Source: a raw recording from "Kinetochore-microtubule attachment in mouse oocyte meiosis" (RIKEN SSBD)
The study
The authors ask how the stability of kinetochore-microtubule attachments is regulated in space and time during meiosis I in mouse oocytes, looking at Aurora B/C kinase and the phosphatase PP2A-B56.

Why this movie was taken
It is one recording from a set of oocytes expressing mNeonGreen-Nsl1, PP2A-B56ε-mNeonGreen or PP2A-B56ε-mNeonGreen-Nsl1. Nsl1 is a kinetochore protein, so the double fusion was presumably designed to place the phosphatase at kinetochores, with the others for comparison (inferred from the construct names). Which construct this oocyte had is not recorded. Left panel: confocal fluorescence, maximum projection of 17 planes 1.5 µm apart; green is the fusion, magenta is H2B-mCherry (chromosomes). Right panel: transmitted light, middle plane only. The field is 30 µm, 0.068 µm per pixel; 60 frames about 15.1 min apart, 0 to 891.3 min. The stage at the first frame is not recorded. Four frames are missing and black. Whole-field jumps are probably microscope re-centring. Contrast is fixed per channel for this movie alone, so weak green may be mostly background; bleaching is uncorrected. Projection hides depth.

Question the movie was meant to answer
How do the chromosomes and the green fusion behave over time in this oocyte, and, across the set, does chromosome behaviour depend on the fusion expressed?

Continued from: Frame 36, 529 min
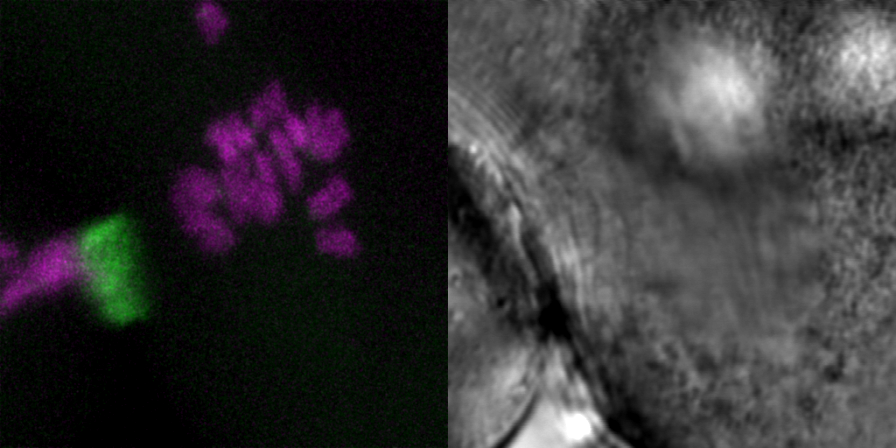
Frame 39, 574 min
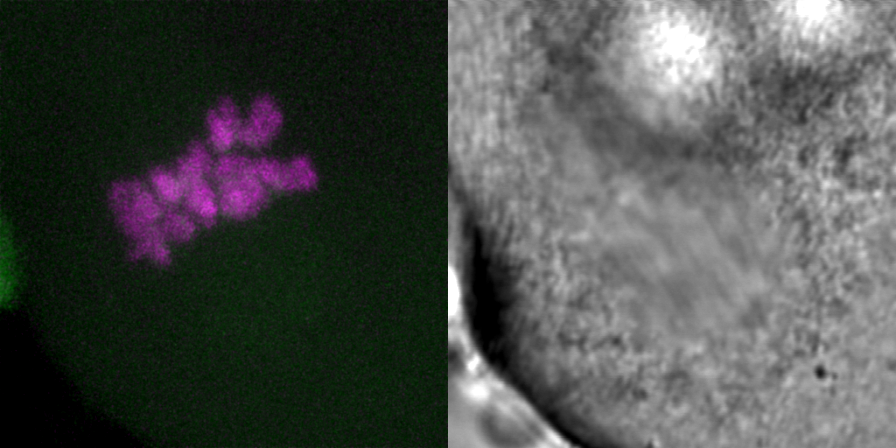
The oocyte is congressing its meiosis II chromosomes into a loose plate, still with excursions along the spindle. By 544 min the two bordering bodies had joined the main group, and the distant one was gone from view, probably recaptured. The plate then loosened: at 559 min single bodies projected from both faces, one nearly 4 µm out. By 574 min those on the polar-body-facing side had rejoined, leaving a band about 14 by 5-6 µm with two bodies just off its opposite face. Striations across the band favour a bipolar spindle, with correctable attachments still being released and remade.

The fusion-labelled midbody moved about 3 µm away from the plate between 544 and 559 min, while chromosomes and cytoplasm shifted together. The polar body may be rolling or the cortex rounding; abscission remains unproven.

The fusion is returning to the chromosomes. Relative to H2B-mCherry it roughly tripled between 544 and 574 min, spreading as a mottled signal along them rather than as the discrete foci of meiosis I. Cytoplasmic signal also rises against the dark space outside the cell. Illumination was brighter at 574 min in every channel, but the rise had begun at 559 min without that, so recruitment and perhaps expression are increasing.

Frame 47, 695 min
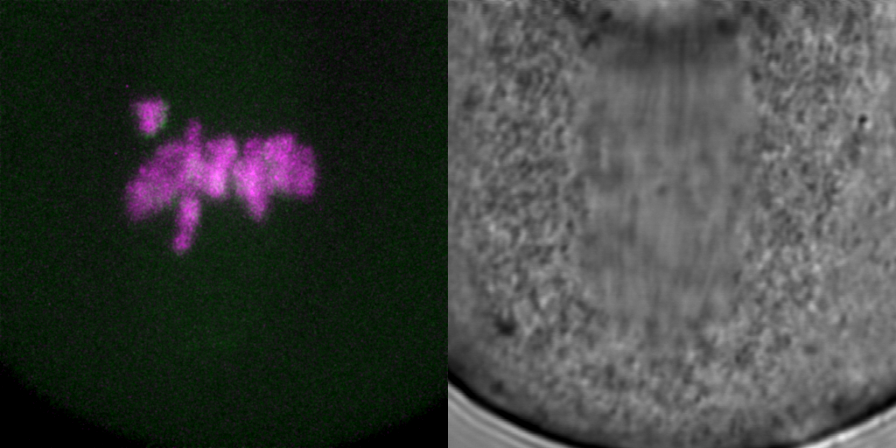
The oocyte has organised most of its meiosis II chromosomes into a plate across a well-formed bipolar spindle, but alignment is incomplete. A striated, granule-free barrel, about 11 µm wide, now lies at right angles to the plate, roughly 13 by 4 µm excluding projections. Spindle axis and plate turned together by about 30-35° after 589 min. Whole-oocyte rolling could contribute, since the cortex shifted too.

One chromosome, probably the same throughout, stayed off one face from 619 min: it touched the plate at 634 min and again at 665 min, moving out after each contact, and remains separate. Others left the plate at 650 min and rejoined by 680 min; a rod now projects about 3-4 µm from the opposite face. Plate formation therefore coexists with repeated loss or imbalance of attachment, though the cause and any effect of the fusion are unknown.

The fusion now covers the whole chromosome set, the outlier included, with brighter streaks in the plate's middle and along one edge of the outlier. Relative to H2B-mCherry it keeps rising and exceeds its metaphase I level, but it is spread over chromatin instead of gathered in foci. Excursions continue despite it. The midbody has left the field.

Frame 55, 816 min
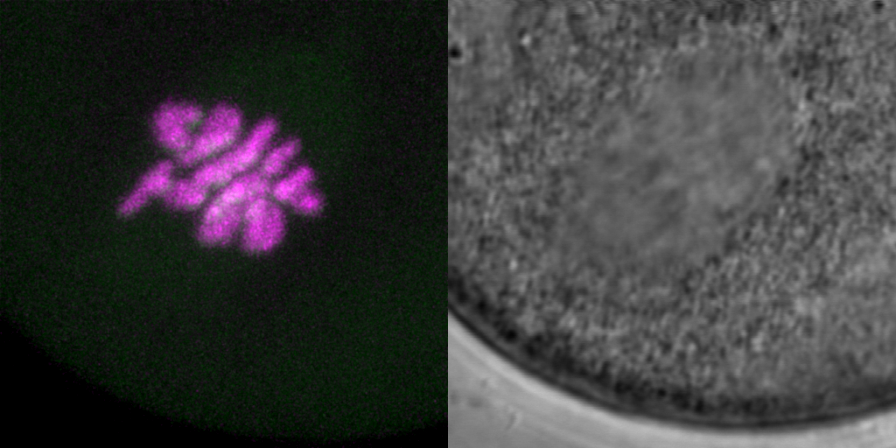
The oocyte is still in meiosis II and has not entered anaphase: its chromosomes remain one set, now opened into parallel rods rather than two separating groups. The compact plate persisted until 740 min, then broadened by 755 min to about 10 µm along the rods and has stayed that way. Because the striated barrel also became a shorter, less distinct oval, the spindle has probably tilted in depth, showing the plate obliquely. Real loosening by unbalanced attachments could contribute, particularly where rods still project. The rods and spindle zone also turned together by roughly 40-45° since 695 min, so spindle or whole-oocyte rotation explains much of the change.

The persistent outlier approached the plate by 710 min, separated slightly at 755 min, and merged in outline with a neighbour at 770 min. Recapture is likely, but overlap could mimic it. The fusion runs along most rods, brightest toward the middle of the set, and its level relative to H2B-mCherry has stopped rising. This supports steady chromosome-wide recruitment but does not report attachment stability.

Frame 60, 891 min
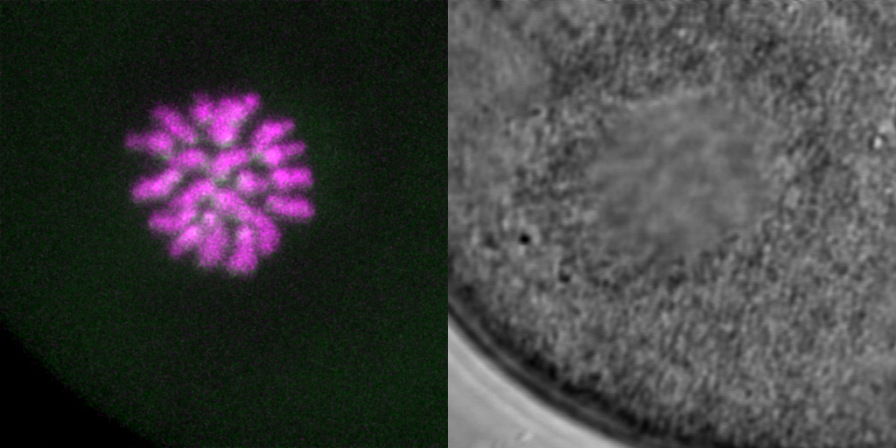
The oocyte is holding its meiosis II chromosomes in a metaphase plate, now seen almost down the spindle axis. Around 831-846 min the set was still oblique, with a long striated spindle zone. From 861 min, and fastest between 876 and 891 min, that zone rounded as the parallel rods fanned into a rosette about 13 µm across. This matches the plate's length when it was edge-on, so my suggestion of real loosening is weakened. Spindle turning or whole-oocyte rolling could produce the tilt.

About 20 bodies can now be roughly counted, as expected for sister pairs. Most arms point outward. The fusion covers them all but, relative to H2B-mCherry, is about twice as strong at the inner ends as at the arm tips. Mouse centromeres are near-terminal, so this fits centromeres gathered inward while arms are pushed out, probably by chromokinesins. A misaligned chromosome could hide in depth, and attachment stability remains unreadable.

Sisters have not segregated, consistent with Emi2-dependent metaphase II arrest. The construct remains unknown; this oocyte alone cannot show the fusion's effect.

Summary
Mouse oocytes halve their chromosomes by repeatedly making, correcting and stabilising kinetochore-microtubule attachments. This oocyte broke down its germinal vesicle between 15 and 30 min, condensed its chromatin and individualised most bivalents by 121 min. Until about 242 min it held them around an open centre, probably a microtubule ball, with fusion-marked kinetochores mostly facing inward. They formed a band by 257 min, and some made excursions of up to 12 µm along the presumed spindle axis before a metaphase I-like plate formed at 347-363 min. Fusion foci at opposite bivalent tips then fit bioriented homologues.

Anaphase I began between 393 and 408 min, about 6.3 h after breakdown. The fusion left kinetochores for the central spindle, which narrowed into a midbody by 438 min. Polar-body chromatin abutted the midbody from 514 min. The retained chromosomes spread by 499 min without a recognisable nucleus, then congressed with repeated excursions. They remained unsegregated on a metaphase II plate, seen nearly end-on at 891 min.

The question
Partly. The movie clearly follows this oocyte's chromosomes: dispersed in a ring (166 min), aligned in meiosis I (363 min), separated (408 min) and held in meiosis II (891 min). It also follows the fusion: diffuse in the germinal vesicle (15 min), first foci at 60-76 min, on most chromosomes by 121 min, brightest on the plate (363-393 min), midzone bands at 408-423 min, a midbody, then a chromosome-wide signal from about 559 min. Three other oocytes of the set show two patterns. One behaves like this one: late, weak foci, then a bright midzone and midbody. Two carry strong foci already in the germinal vesicle and keep them through anaphase without a midzone band, as expected if the fusion contains Nsl1. This argues against Nsl1 alone here and favours a construct that localises like PP2A-B56ε, but the double fusion is not excluded, since the set's file names seem to list only Nsl1 and B56ε-Nsl1 fusions. Breakdown to anaphase I took about 5.8 and 6.3 h in the first pair and 6.5 and 7.0 h in the second. Four oocytes of unrecorded construct cannot show whether behaviour depends on the fusion, and attachments are not visible.

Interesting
1. The fusion shifts from kinetochores to the midzone within 15 min of anaphase. It may act on central-spindle assembly or cytokinesis, as PP2A-B56 does with KIF4A in human cells [PMC7108865], or simply bind bundled microtubules. The relocation is clear; its function is a guess. Image known constructs with labelled tubulin, and compare B56 mutants that cannot bind substrate motifs.

2. The number of foci stayed near 45 from 166 to 363 min while fusion on the chromosomes rose about fourfold, as bivalents went from ring to plate. Gradual phosphatase loading could help attachments stabilise late, or the rise may only reflect growing expression. The rise is well supported, the cause is not. Normalise to a constitutive kinetochore marker and test with cold-stable microtubule assays in known constructs.

3. Individual chromosomes left and rejoined the meiosis II plate until at least 680 min, although fusion on the chromosomes had by then passed its metaphase I level. It was spread over chromatin rather than gathered in foci, so phosphatase at the attachment site itself might still be low. Excursions are well supported, the link is speculative. Label kinetochores and tubulin in 3D, and retarget or inhibit PP2A after polar body extrusion.

